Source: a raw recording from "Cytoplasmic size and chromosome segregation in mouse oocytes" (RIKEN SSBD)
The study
The authors artificially halve or double the cytoplasm of mouse oocytes, film them and controls through meiosis I, and ask whether cytoplasmic size affects the acentrosomal spindle and the chromosomes.

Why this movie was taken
It is one recording of many, made to compare oocytes of different cytoplasmic size; it was not chosen for what it shows and may be uneventful. Whether this oocyte is halved, doubled or a control was not recorded, nor was the stage at the first frame. Confocal. Left panel: fluorescence, maximum projection of 11 planes 4 µm apart; green (EGFP) is probably spindle microtubules and magenta (mCherry) probably chromosomes, both inferred because the archive names no markers. Right panel: transmitted light, middle plane only. Field 53 µm, 0.119 µm per original pixel; 162 frames about 5.17 min apart, 0 to 832.1 min. Forty frames are missing and black. Whole-field jumps are probably the microscope re-centring. Images are smoothed, gamma 0.8, with fixed contrast per channel, so a weak channel may show mostly background; bleaching is uncorrected.

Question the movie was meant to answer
How do the spindle and chromosomes behave over time in an oocyte of this cytoplasmic size?

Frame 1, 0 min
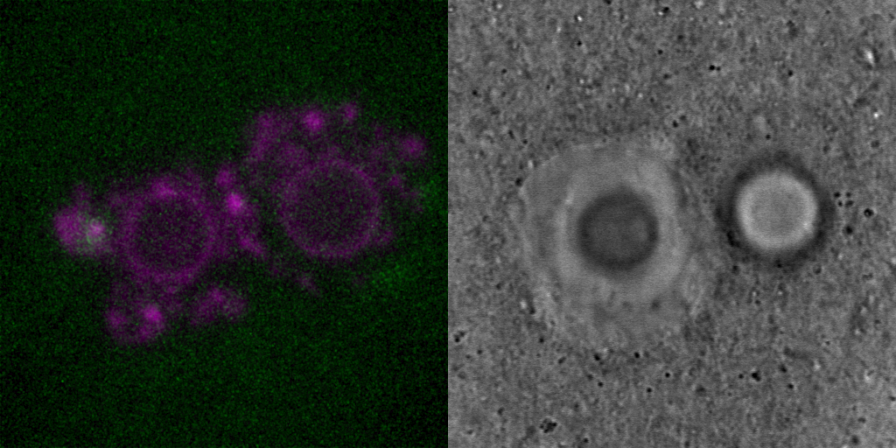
A fully grown mouse oocyte waits in prophase I with its chromosomes inside a large nucleus, the germinal vesicle. When meiosis resumes, the envelope breaks down, the chromosomes condense into bivalents, and microtubules build a spindle without centrosomes, using many acentriolar organizing centres (MTOCs). Cytoplasmic volume sets how much material the spindle draws on and how far nuclear factors are diluted, so the study asks whether size affects spindle organization and chromosome segregation.

This cell is still in prophase arrest, apparently with two germinal vesicles. Chromatin encircles two nucleoli, each about 10 µm across, with further clumps around them, the surrounded-nucleolus arrangement typical of fully grown oocytes. Transmitted light shows one clear nucleus about 22 µm wide; the other nucleolus lies out of focus, so its nucleus probably sits at a different depth. No membrane separates them, which suggests two oocytes fused into one, though the field is too small to show the cell's outline and stacked separate oocytes remain possible.

The presumed microtubule reporter is diffuse and weaker over the nuclei. Faint patches beside each nucleus may be MTOCs. No spindle exists yet, and the chromosomes have not condensed into separate bivalents.

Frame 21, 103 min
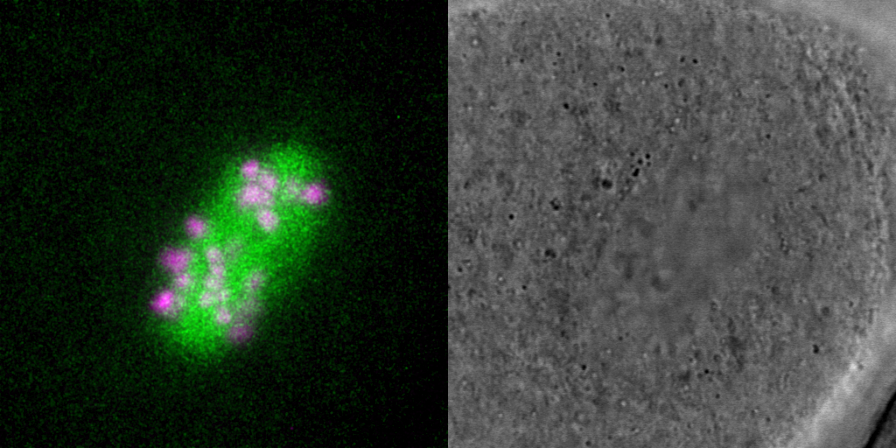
The oocyte has resumed meiosis and entered prometaphase I. The nucleus and both nucleoli are still intact at 26 min; by 47 min the envelope is gone, only a clear patch remains, and chromatin has collapsed into dense masses, as expected when CDK1 activity dissolves the envelope. Microtubules were then only small patches beside the chromatin, probably MTOCs. By 78 min they formed a ball around the chromosomes, probably through Ran-GTP-driven nucleation.

Between 88 and 103 min the array nearly doubled its length, from about 15 to 28 µm, with broad ends and no sharp poles. Kinesin-5 sliding antiparallel microtubules apart is a likely cause, as in other mouse oocytes [PMC12457643]. The chromosomes separated into compact bodies, presumably bivalents, scattered along the spindle rather than aligned.

The second chromatin mass moved away rather than joining in. It lay about 18 µm from the first at the start, 30 µm away at 47 min, and was leaving the field at 57 min. The filmed mass gained no chromatin signal between 47 and 78 min, and about 18–20 bodies are resolvable, so this spindle probably carries one set of 20 bivalents. The second set must lie elsewhere in the same cytoplasm or in another oocyte.

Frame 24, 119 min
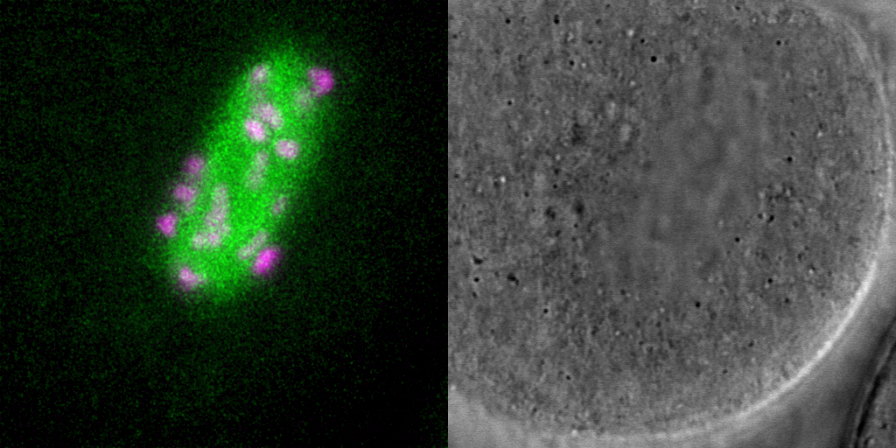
The spindle is still lengthening in prometaphase I, but the chromosomes have not gathered at its equator. Over 16 min the microtubule array grows from about 28 to 32 µm at nearly constant width, slower than its initial doubling, which fits continued sliding of antiparallel microtubules. Its ends remain broad, so the MTOCs have probably not been gathered into focused poles.

Bivalents now spread along nearly the whole array, several at its edge and some close to either end. Some inner bodies look like rods parallel to the spindle axis, perhaps bivalents pulled toward both poles, though overlap in projection could mimic this. In other mouse oocytes, kinetochores at this stage mostly contact microtubule sides, and stable end-on attachments develop by anaphase I [PMC7253481].

The spindle excludes granules and lies nearer one side of the cell. Only that side's edge is in view: granular cytoplasm and diffuse reporter continue out of the field on the other side, so the cell's diameter cannot be measured here and the fusion question stays open.

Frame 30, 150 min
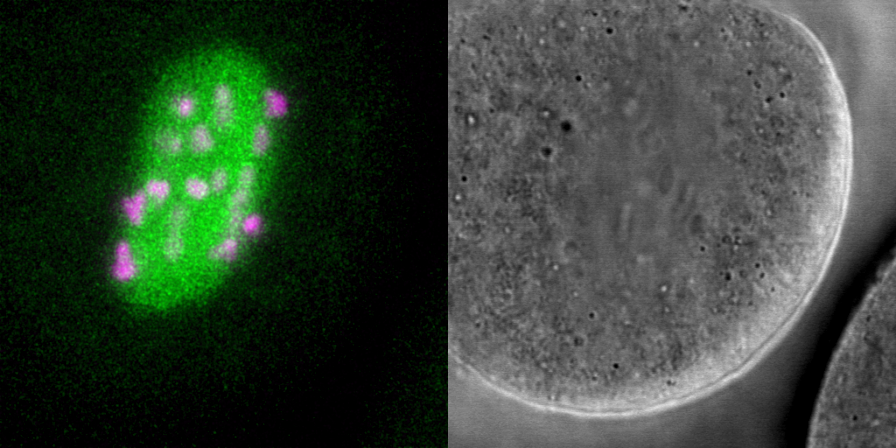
The spindle has stopped lengthening and its chromosomes are starting to leave its ends, an early step of congression in prometaphase I. The microtubule array stays near 32 µm long and becomes slightly broader, so outward sliding is probably now balanced by crosslinking or by limits on polymer supply. The ends are still blunt.

The retreat is small so far. Bivalents spread over about 28 µm of the spindle at 119 min, 24 µm by 140 min, and no less at 150 min. A body at one end of the axis at 134–140 min is gone by 145 min, and at 150 min only about 2–3 µm of microtubules lies beyond the outermost bodies at each end. Chromokinesins pushing chromosome arms, or kinetochores gliding along microtubule sides, are plausible drivers. There is no metaphase plate yet: bivalents still span most of the spindle, several at its edge, and change places between frames, as expected before stable attachment.

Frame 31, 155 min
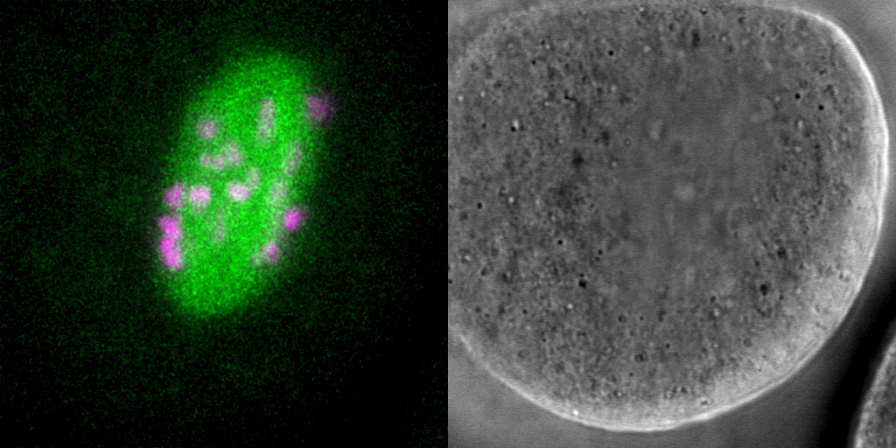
Congression is continuing in prometaphase I: bivalents move inward along a spindle of unchanged length. The array stays near 32 µm while the chromosomes' spread along it falls from about 25 to 22 µm. Several inner bodies in one half shift 1–3 µm toward the middle, and the outermost body on the opposite flank moves in by about 2 µm. Such modest steps in 5 min fit chromokinesins pushing arms or kinetochores gliding along microtubule sides.

Progress is uneven. Edge bivalents on one flank rearrange: one lies nearer the equator, while others now form a close row. Another remains outside the array near the opposite end; its dimming may be a shift in depth. There is still no plate, and the ends, slightly more rounded, remain unfocused.

More of the cell outline is now visible, about 50 µm from top to bottom of this plane, but the far side still runs out of the field. One chord does not give the cell's size, so this view cannot tell a halved oocyte from a larger one cut away from its equator.

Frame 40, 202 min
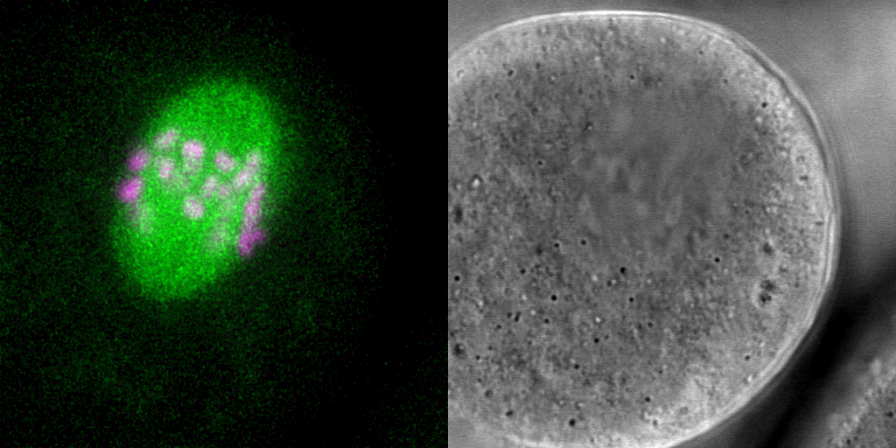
The bivalents have congressed into an equatorial band, but not yet a tight metaphase plate, so the oocyte is in late prometaphase I. Most of the gathering happens between 165 and 186 min: the chromosomes' spread along the spindle is still 21 µm at 165 min, 15 µm at 176 min and 11–12 µm by 186 min, then stays about the same. The straggler outside the array near one end has joined the band's edge by 176 min, which supports its being transported rather than lost.

Several bivalents become rods parallel to the spindle axis at 176 min, as expected if kinetochores are being pulled toward both poles, although stable end-on attachment cannot be judged here. Other bivalents stay on the spindle's flanks and still shift, perhaps part of a belt around its surface like that described in other mouse oocytes [PMC12457643].

The spindle then changes from about 31 to 27–28 µm long, mostly between 176 and 196 min, and looks slightly broader with blunt ends. Sliding may be giving way to inward forces, but tilting in depth would also shorten the projection.

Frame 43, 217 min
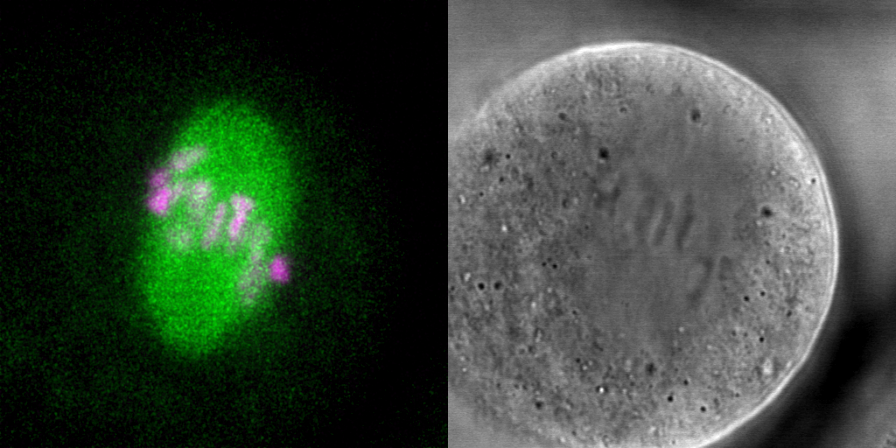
The inner bivalents have lined up along the spindle axis, suggesting that more of them are being pulled toward opposite poles in late prometaphase I. At 202 min most inner bodies look round or stubby; now two near the equator are narrow rods about 5–6 µm long. Transmitted light shows similar parallel rods in a single plane, so overlap in the projection cannot explain them all. Opposing kinetochore forces probably turn and stretch each bivalent. However, the spindle axis also turned by about 14° in the 15 min without frames, so a change of viewing angle could reveal existing rods, and stable attachment remains unproven.

There is still no compact plate: the chromosomes form an oblique band, looser than before at about 14 µm along the axis compared with 11 µm, and a few bodies remain at or just outside both flanks.

The spindle measures about 30 µm, up from 27–28 µm, with little change in width. This reversal makes my suggestion of sustained inward forces less likely; tilting or a fluctuation fits better. Its ends remain broadly rounded rather than focused.

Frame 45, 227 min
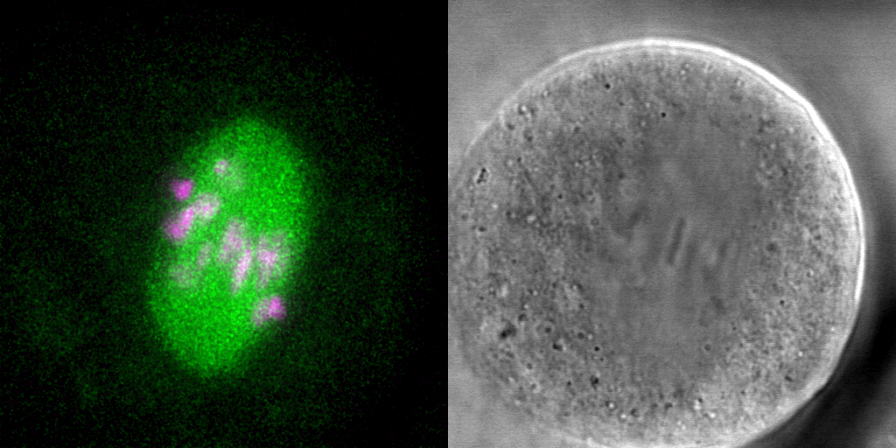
The oocyte remains in late prometaphase I: individual bivalents keep moving, but the population comes no closer to a plate. The chromosome band stays oblique and about 15 µm deep along a spindle still near 31 µm long, so the gathering seen up to 176 min has stalled rather than slowed on its way to alignment.

The restless chromosomes are mainly those on the flanks. Two neighbours on one side separate by 222 min and remain apart; on the opposite side the straggler first slips about 3 µm away from the equator, then meets a paler body at the spindle edge by 227 min. Such back-and-forth suggests changing, incomplete attachments, although some apparent movement could come from the spindle rolling.

Rods parallel to the axis persist among the inner bivalents, including one sharp rod in transmitted light, which fits sustained opposing pulls there. The spindle ends remain broad, with no sign of migration toward the cortex.

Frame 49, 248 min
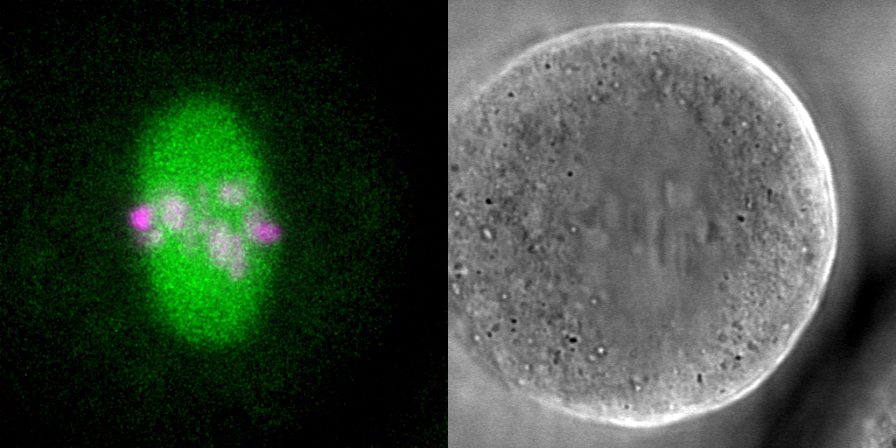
The chromosome band has tightened and levelled across the spindle in late prometaphase I, but the levelling could be the spindle rolling. The tightening comes first: the band's depth falls from about 15 to 11 µm by 238 min while the axis barely turns, so some bivalents have probably moved inward. The band stays oblique until then. By 248 min the outermost bivalents on the two flanks lie about 1–2 µm from the equator, compared with roughly 5–6 µm on opposite sides of it at 227 min. Kinetochores correcting unequal pulls could bring them in. However, the spindle axis turns by about 20° over the same 10 min, and rolling about that axis could hide an unchanged oblique band along the viewing direction. The inner bodies, now broader and overlapping, fit such a roll.

The band still spans about 10 µm, so this is not yet a compact plate. Transmitted light still shows rods parallel to the spindle axis, consistent with opposing pulls. The spindle remains about 30 µm long with broad ends, without cortical migration. Cytoplasm continues out of the field on one side, so the outline, about 48 µm tall, does not show the cell's full size.

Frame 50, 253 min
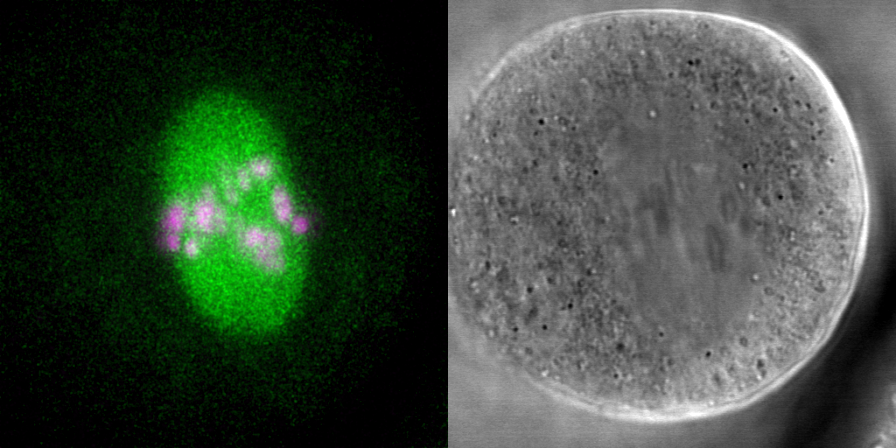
The bivalents now look arranged around the spindle rather than across a plate, so the oocyte is still in late prometaphase I. In projection they form an open oval about a microtubule-filled region with little chromatin, clearer than at 248 min. This fits the prometaphase belt described in other mouse oocytes [PMC12457643], with bivalents kept near the spindle surface, perhaps by polar ejection forces, and the belt seen obliquely because the spindle has tipped or rolled.

The axis has turned by a further 6° or so. On one flank an overlapping pair now resolves into an axis-parallel rod and a rounder neighbour outside the array; on the other, the outermost bright body is replaced by two adjoining ones. Such simultaneous changes favour rotation over independent movement. The chromosomes span about 12 µm along the axis, slightly more than at 248 min, which makes the earlier levelling look more like rolling than renewed alignment.

Rods in transmitted light still follow the spindle axis, consistent with bipolar pulling. The spindle stays near 29–30 µm long and broad-ended, without approaching the cortex.

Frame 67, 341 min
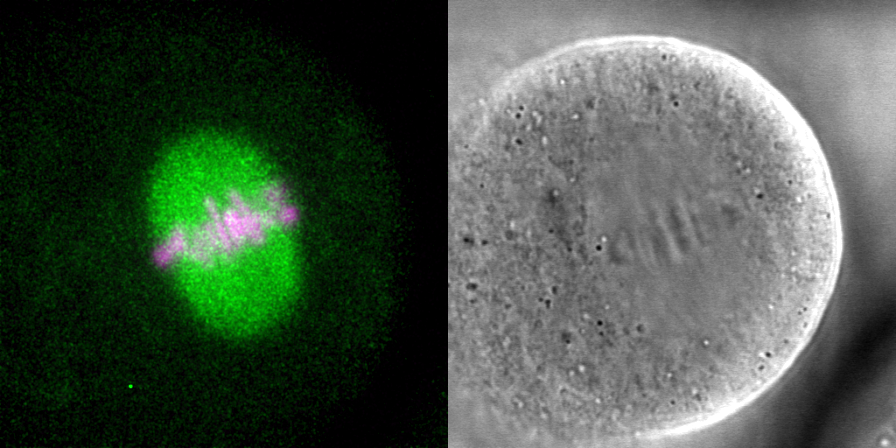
The bivalents have gathered into a recognisable metaphase plate, after one of them had wandered almost to a pole. At 269 min the chromosomes were still loosely scattered over about 13 µm, with one flank body about 8 µm from the equator. By 289 min a body on that flank lay nearly 10 µm out, some 4 µm from the spindle's end, probably the same bivalent carried poleward by unbalanced pulling or along the spindle's side. By 305 min nothing remained there and the chromosomes spanned only 7 µm, so the straggler was apparently recovered and the band closed within 16 min. No frames show how.

Alignment was not yet secure: at 320–326 min one inner bivalent lay almost 5 µm poleward, with a thin chromatin strand running back toward the band at 326 min. By 341 min no separate body remained there, and slender rods occupied roughly that position. Perhaps a bivalent lost an attachment and then re-centred, though overlap could create the strand.

The plate is now about 7 µm deep, little more than one bivalent's length, and transmitted light shows a row of parallel rods, strengthening the case for bi-orientation. The spindle shortened from about 29 to 25–26 µm, perhaps through inward kinetochore tension, though tilt remains possible. Homologues have not separated, and the spindle has not reached the cortex.

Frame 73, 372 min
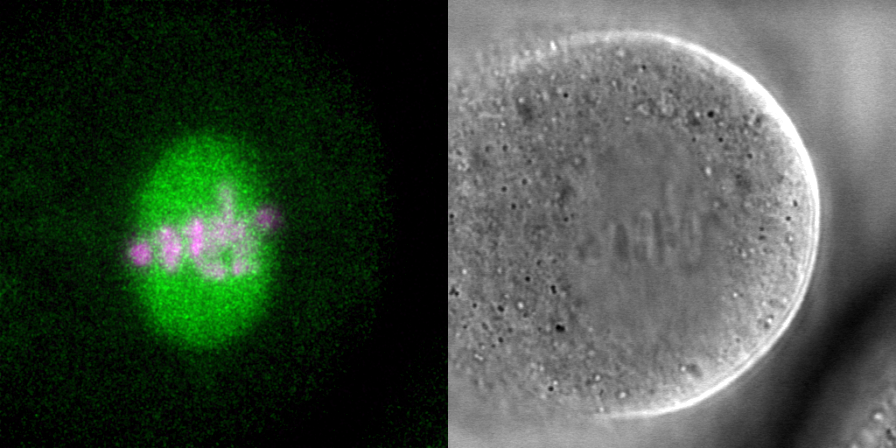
The oocyte is still in metaphase I, but its plate is less secure or less flat than it looked. Through 362 min the bivalents keep a fairly narrow band about 7 µm deep; by 367 min chromatin spans about 12 µm along the spindle, and at 372 min bodies on one side outline an oval around a region filled with microtubules. The spindle axis turns by about 20° over the interval, and one of two flank bodies moves inside the outline, so rolling or tipping of a belt-like plate probably explains much of this sudden change.

A thin chromatin strand nevertheless reaches about 6–7 µm from the equator at both times, perhaps an unevenly pulled bivalent. Because similar chromatin protruded at 326 min, my suggestion that it re-centred by 341 min may be wrong: rotation could have hidden it. Transmitted light still shows parallel rods, supporting bipolar pulling on most bivalents. The spindle stays near 25–26 µm long and broad-ended, with no homologue separation or approach to the cortex.

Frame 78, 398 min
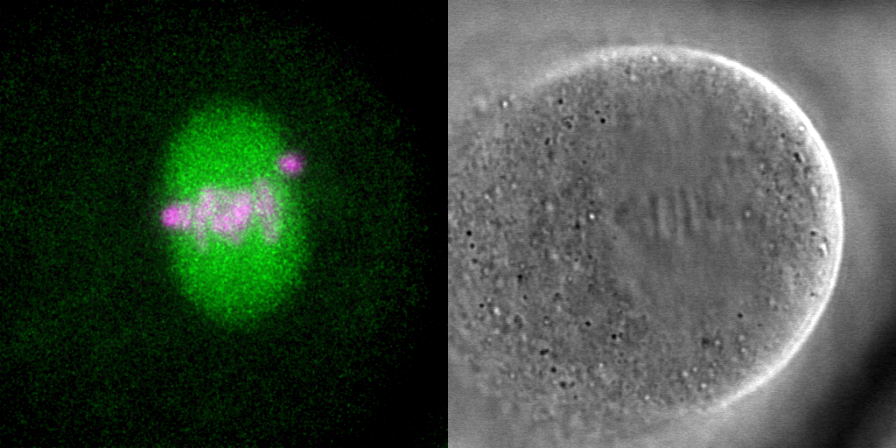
The spindle appears to have begun moving pole-first toward the cortex, while one bivalent drifts out of the metaphase plate. The leading pole's gap to the cell edge narrows from about 12 to 6 µm by 393 min, then holds, while the opposite gap widens. In other mouse oocytes, actin assembled by formin-2 and Spire drives such migration. A tilted cell or shifted focal plane could mimic some of it.

A rounded flank bivalent lies about 2–3 µm toward the leading pole at 372 min, 4 µm at 393 min and 5–6 µm at 398 min, just outside the array. Rolling cannot shift it along the axis, and the plate stays narrow, so it has probably lost balanced attachment and is being carried poleward along the spindle's surface.

The other bivalents again form a 7 µm band of parallel rods, without the poleward strand or oval, supporting rotation as the cause of the 372 min broadening. The spindle remains 26–28 µm long, with no homologue separation.

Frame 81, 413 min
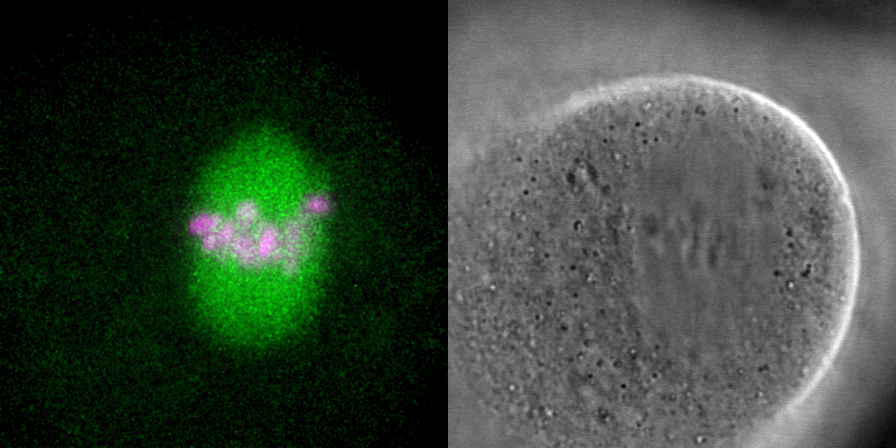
The displaced bivalent does not continue toward the pole. It holds about 5–6 µm from the equator through 408 min, then lies just under 5 µm away at 413 min, so my suggestion of steady poleward transport now looks wrong. At 408 min a slender chromatin strand about 7 µm long joins this body to the plate; at 413 min the strand is no longer distinct. One kinetochore may have been pulled poleward, stretching a bivalent still tethered at the plate before it recoiled. A loose bivalent overlapping a rod as the spindle rolled would look similar.

A second, inner bivalent now sits about 3 µm off the equator toward the same pole from 403 min, so the plate is losing order in more than one place. The spindle also rocks, its axis swinging by about 10° one way, back, and again, and several plate bivalents look rounder, with less regular rods in transmitted light. Homologues have not separated, consistent with continued metaphase I.

Migration has stalled, with the leading pole still about 5–7 µm from the cell edge. That pole looks more tapered at 413 min, perhaps only from tipping.

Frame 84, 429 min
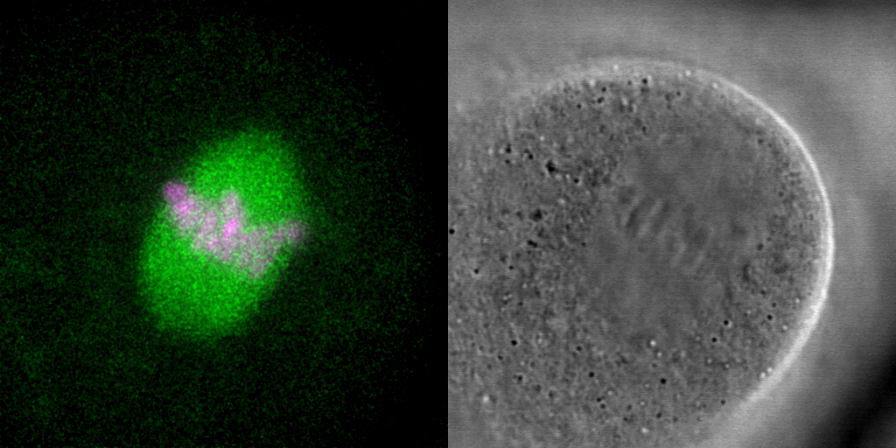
The spindle swings round within metaphase I without getting closer to the cortex. Its axis turns by about 24°, most of it after 419 min, while its projected length stays near 26 µm and the gap ahead of the leading pole remains about 5–6 µm. The rods in transmitted light turn with it and stay parallel to the axis, as expected if the kinetochores remain under bipolar tension. Actin-driven forces could pivot the spindle, but rotation of the whole oocyte would look similar. The leading pole is broad again, so its brief taper was probably tipping.

The displaced flank bivalent stays a little over 4 µm poleward at both 419 and 429 min; it becomes dimmer and adjoins the plate, probably by shifting in depth rather than by re-centring. At 419 min a separate-looking rod lies directly beneath it, which weakens my stretched-bivalent suggestion for the 408 min strand. The inner body is displaced toward the same pole too, by about 3–4 µm, so at least two bivalents are still unevenly held. Homologues have not separated.

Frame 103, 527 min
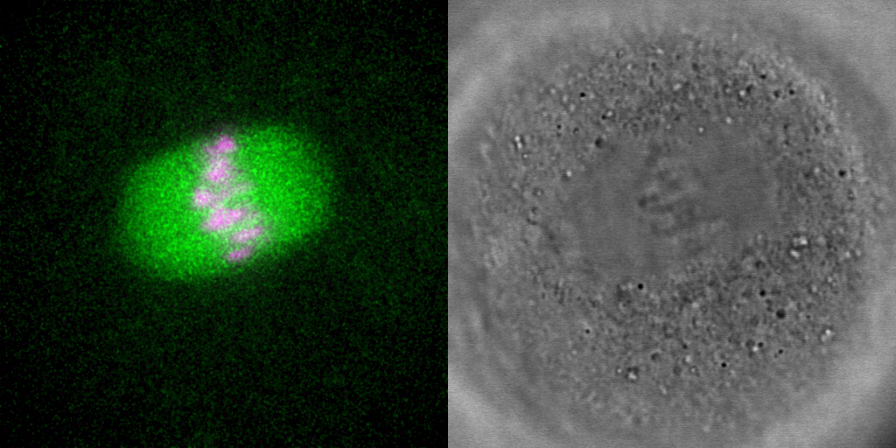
The oocyte stays in metaphase I while its displaced bivalents draw back toward the plate, so opposing pulls look better balanced. A round inner body lies about 3–5 µm toward the leading pole from 444 to about 496 min. On one flank, a bivalent and neighbouring rod form a bent strand about 8 µm long at 496 min. A separate body about 5 µm poleward at 512 min lies about 4 µm out at 522 min. At 527 min none stands clear, but that is a single frame and a small roll could hide it. Error correction and biorientation could explain the gradual return. The chromatin is now about 7 µm deep, near the equator, with several rods along the axis.

The axis swings by about 54° up to 506 min, in bursts separated by a pause, then turns back by about 11°, while the spindle stays near 26 µm long. The leading pole is now about 10 µm from the visible edge, so the earlier pole-first migration was not sustained, or was partly projection. However, the edge has blurred, suggesting a non-equatorial plane: the spindle could be nearer the cortex in depth, and outline-based size estimates are less reliable. Homologues have not separated.

